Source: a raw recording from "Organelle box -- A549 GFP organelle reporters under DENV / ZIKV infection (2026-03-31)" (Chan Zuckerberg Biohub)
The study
Live A549 human lung adenocarcinoma cells, each well carrying one GFP-tagged organelle marker, were imaged in 3D every 6 hours on a spinning-disk confocal, either uninfected (two wells), with Dengue virus or with Zika virus. The collection lets organelles be compared across these conditions over time.

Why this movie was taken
It is one of 9 fields from the Dengue well (C1) with this marker, not chosen for what it shows. Left panel: GFP-tagged SEC61B, a marker for endoplasmic reticulum, as a maximum projection that may not span the cells' whole depth. Right panel: label-free phase of the same field, one plane. There are only 3 frames, at 0, 6 and 12 h after the first; filming began a few hours after virus was added, exact delay and dose not given. Later frames had no cells in focus and were cut. Scale 0.352 µm per pixel. Fluorescence is shown with gamma 0.7 and fixed contrast; the brightest parts can saturate. Bleaching, drift and focus are uncorrected. No channel reports which cells are infected, and cells can move, divide or detach unseen between frames.

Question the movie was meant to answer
Does the distribution or brightness of the endoplasmic reticulum marker, or the look of the cells, change over time in a well given Dengue virus, and how does this compare with uninfected and Zika wells?

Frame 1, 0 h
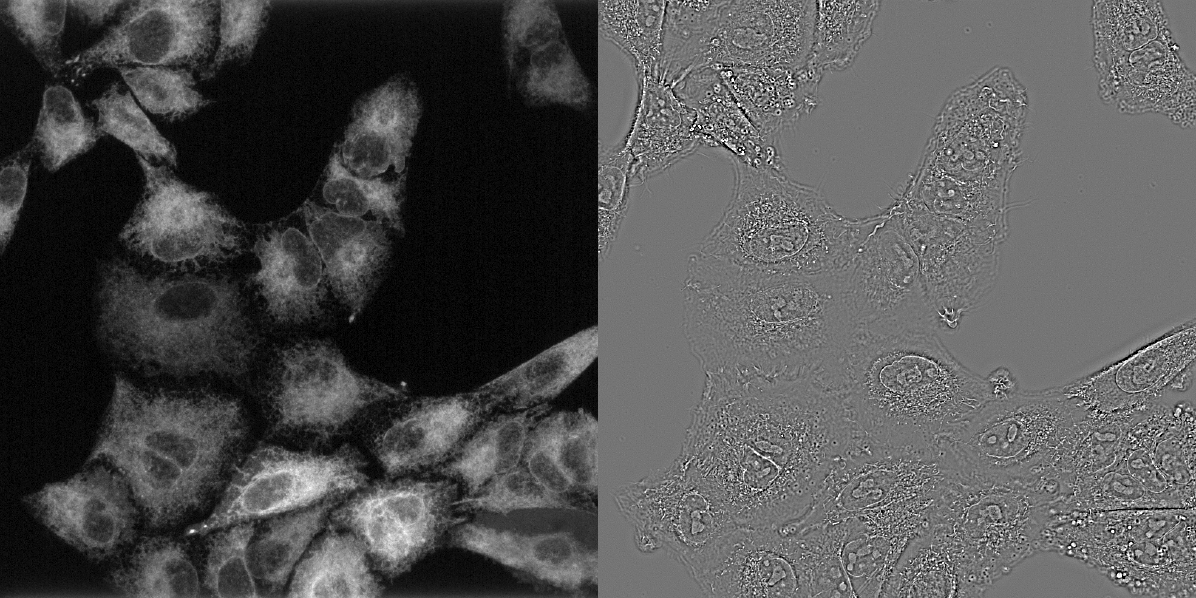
Dengue virus builds its replication sites from the endoplasmic reticulum (ER), the membrane network followed here in A549 lung carcinoma cells. SEC61B is a small tail-anchored subunit of the Sec61 translocon, the channel that passes new proteins into or across the ER membrane, so GFP-SEC61B outlines the ER and the nuclear envelope continuous with it. In other work, Dengue's polyprotein is made and inserted at this membrane, and viral proteins such as NS4A and NS4B help bend it into invaginated replication vesicles and convoluted membranes, often near the nucleus. The movie asks whether such remodelling alters the ER at this scale; single vesicles, about 90 nm wide, are too small to resolve.

For now the ER looks ordinarily organised. Most cells have thin nuclear rims, dense ER around or to one side of the nucleus, and a lacy network thinning toward the edge; phase shows flat lamellae reaching past the dense ER, with intact nuclei and nucleoli. The cells are spread in a patchy, subconfluent layer. Marker level differs widely, with one broad, dim cell beside brighter neighbours, probably from uneven expression or cell thickness. Because filming began only hours after virus addition, this normal look cannot tell early infection from none.

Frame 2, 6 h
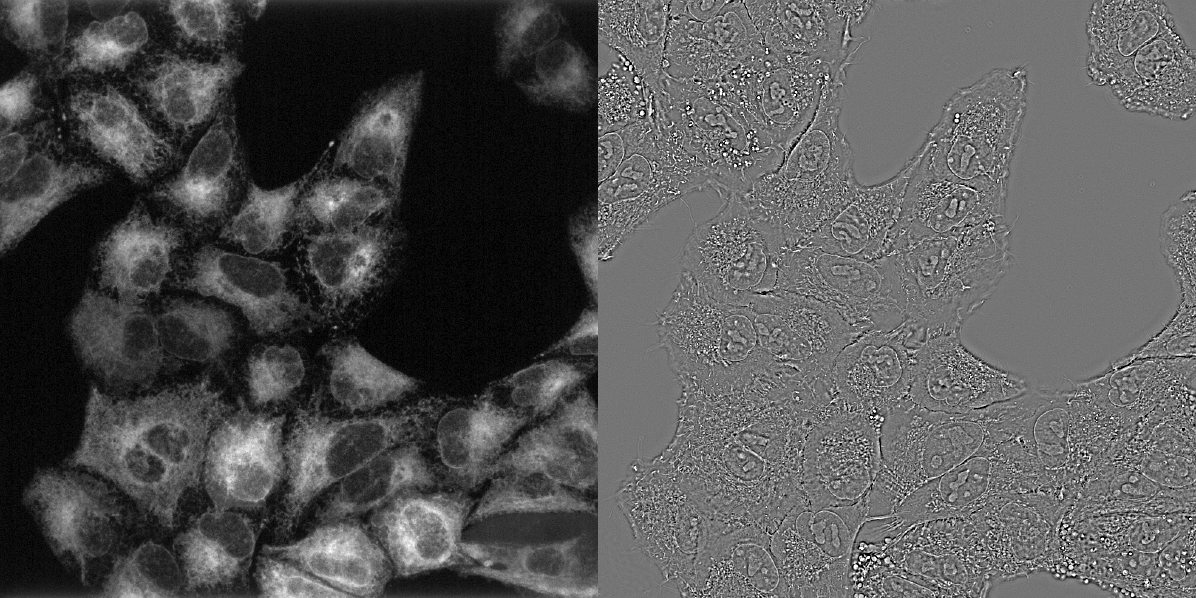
The layer is still growing and rearranging, so any early infection has not stopped these cells from spreading or, probably, dividing. Where the single broad, dim cell lay, two similarly dim cells now sit with their nuclei side by side; they are probably its daughters, each inheriting part of its ER and marker, though mitosis fell between frames. Their neighbour keeps two nuclei within one ER network, so it was already binucleate and has stayed so.

Several cells now concentrate SEC61B into a tighter patch beside the nucleus, a modest change that the uninfected wells hardly show at this time. At the free edge of the island, two cells have brighter ER around a small dark centre. Both had a fainter version at 0 h, and uninfected cells can have such a spot too, so the centre is probably ordinary Golgi or centrosome territory; what is new is the ER thickening around it. Dengue remodelling could gather ER this way, but cell shape and thickness could contribute. The sparse outer network is no sign of infection, since uninfected cells thin out at their edges too. Nuclear rims remain intact, and phase shows no widespread rounding or death.

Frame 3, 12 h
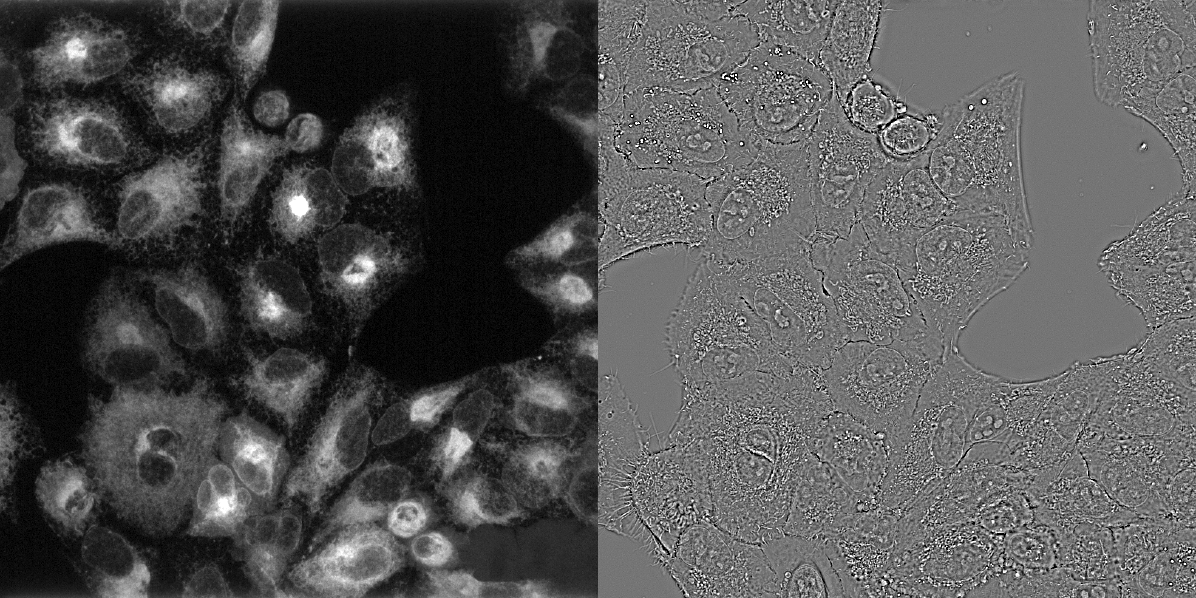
Many cells now gather their ER into a compact mass beside the nucleus, the clearest change so far and the pattern expected if Dengue is remodelling the membrane. Uninfected cells with the same marker keep broad, diffuse ER at this time, so growth, crowding or the marker alone is unlikely to explain it. In cells near the free edge, SEC61B forms intensely bright masses, one saturated and two wrapped around a dark centre. Those two cells had a faint dark centre from the start, so ER is probably piling up around an existing Golgi or centrosome region. In other work, Zika and Dengue condense ER into a ring-shaped compartment, and the Zika ring is organised by the centrosome (PMC8699624). Phase still shows these cells flat with broad lamellae, which weakens rounding as the cause. Convoluted membranes and vesicle clusters could fill the masses; ER stress remains possible.

The response is uneven but wide. Some neighbours keep a diffuse network; the two dim cells now each have a small patch beside the nucleus, weak only against their brighter neighbours. The binucleate cell stays even across most of its cytoplasm but has a bright crescent against its nuclei. That fits asynchronous infection, which no signal here confirms. Nuclear rims persist. Two small, round, touching cells at the upper gap are probably new daughters, though early detachment is possible.

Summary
Dengue virus copies itself on membranes it remodels from the endoplasmic reticulum (ER), so the shape of this network may reveal infection, although no cell here is identified as infected. At 0 h, the A549 cells have intact nuclear rims, dense ER around or beside the nucleus, and a lacy network thinning toward the edge, much like uninfected cells. By 6 h, the layer has filled in and rearranged, two dim cells have probably arisen from one, and some cells gather SEC61B more tightly beside the nucleus. By 12 h, many cells carry compact, very bright masses there, some around a dark centre. The cells mostly stay flat and spread with intact nuclear rims, so this is reorganisation without widespread death. Viral proteins may be gathering ER membrane, to differing degrees: the dim pair form small patches, and the large binucleate cell keeps a mostly even network with a bright crescent at its nuclei. Small round pairs suggest that division continues.

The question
Yes, in this Dengue well the ER marker changes: fairly diffuse at 0 h, it concentrates beside the nucleus in some cells at 6 h and in many at 12 h, where local brightness rises even to saturation. Mean SEC61B signal over the cell-covered area barely changes, so existing ER is probably packed more densely rather than the marker rising overall, though the projection may miss part of the cell. Phase shows a fuller layer and a few small round cells, but no general damage. A second Dengue field changes the same way by 12 h. One field from each of two uninfected wells kept diffuse ER through 12 h, with no saturated masses, although their outer ER is also sparse. In two Zika fields the masses are already plain at 6 h; by 18 h some cells also have scattered bright ER bodies and lobed nuclei, and some have broken into clumps of vesicles. In other work, too, Dengue's compact ER compartment matures later than Zika's (PMC8699624). The comparison supports a virus effect, but with one well per virus and no infection marker it cannot prove one, or say which cells are infected.

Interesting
1. Some ER masses at 12 h surround a dark centre. Two of these cells had a faint dark spot at 0 h, and uninfected cells can have one, so ER is probably packing around the normal Golgi or centrosome region rather than around something wholly new. In Zika infection the centrosome organises a ring-shaped ER compartment (PMC8699624). Staining for GM130, pericentrin, NS3 and double-stranded RNA, then correlative electron microscopy, would test this here.

2. The binucleate cell and the dim pair lack the large bright masses of their neighbours, yet each has a smaller dense patch by its nuclei. They could be infected later, respond less, or simply have less marker to show. Overexpression alone is an unlikely cause, since uninfected cells of similar typical brightness do not clump, but it could add to a viral effect. Staining the same cells for viral protein, and comparing clumping with marker level in each cell, would test this.

3. Two pairs of small round cells, about 12 to 14 µm across, appear at 12 h, one in the upper gap and one in the lower island. They are probably new daughters, which would mean some cells still divide as others reorganise their ER; rounding before detachment is possible. Imaging every 10 minutes with DNA and viability dyes, plus an infection reporter, would show whether infected cells divide and how they share the ER masses.

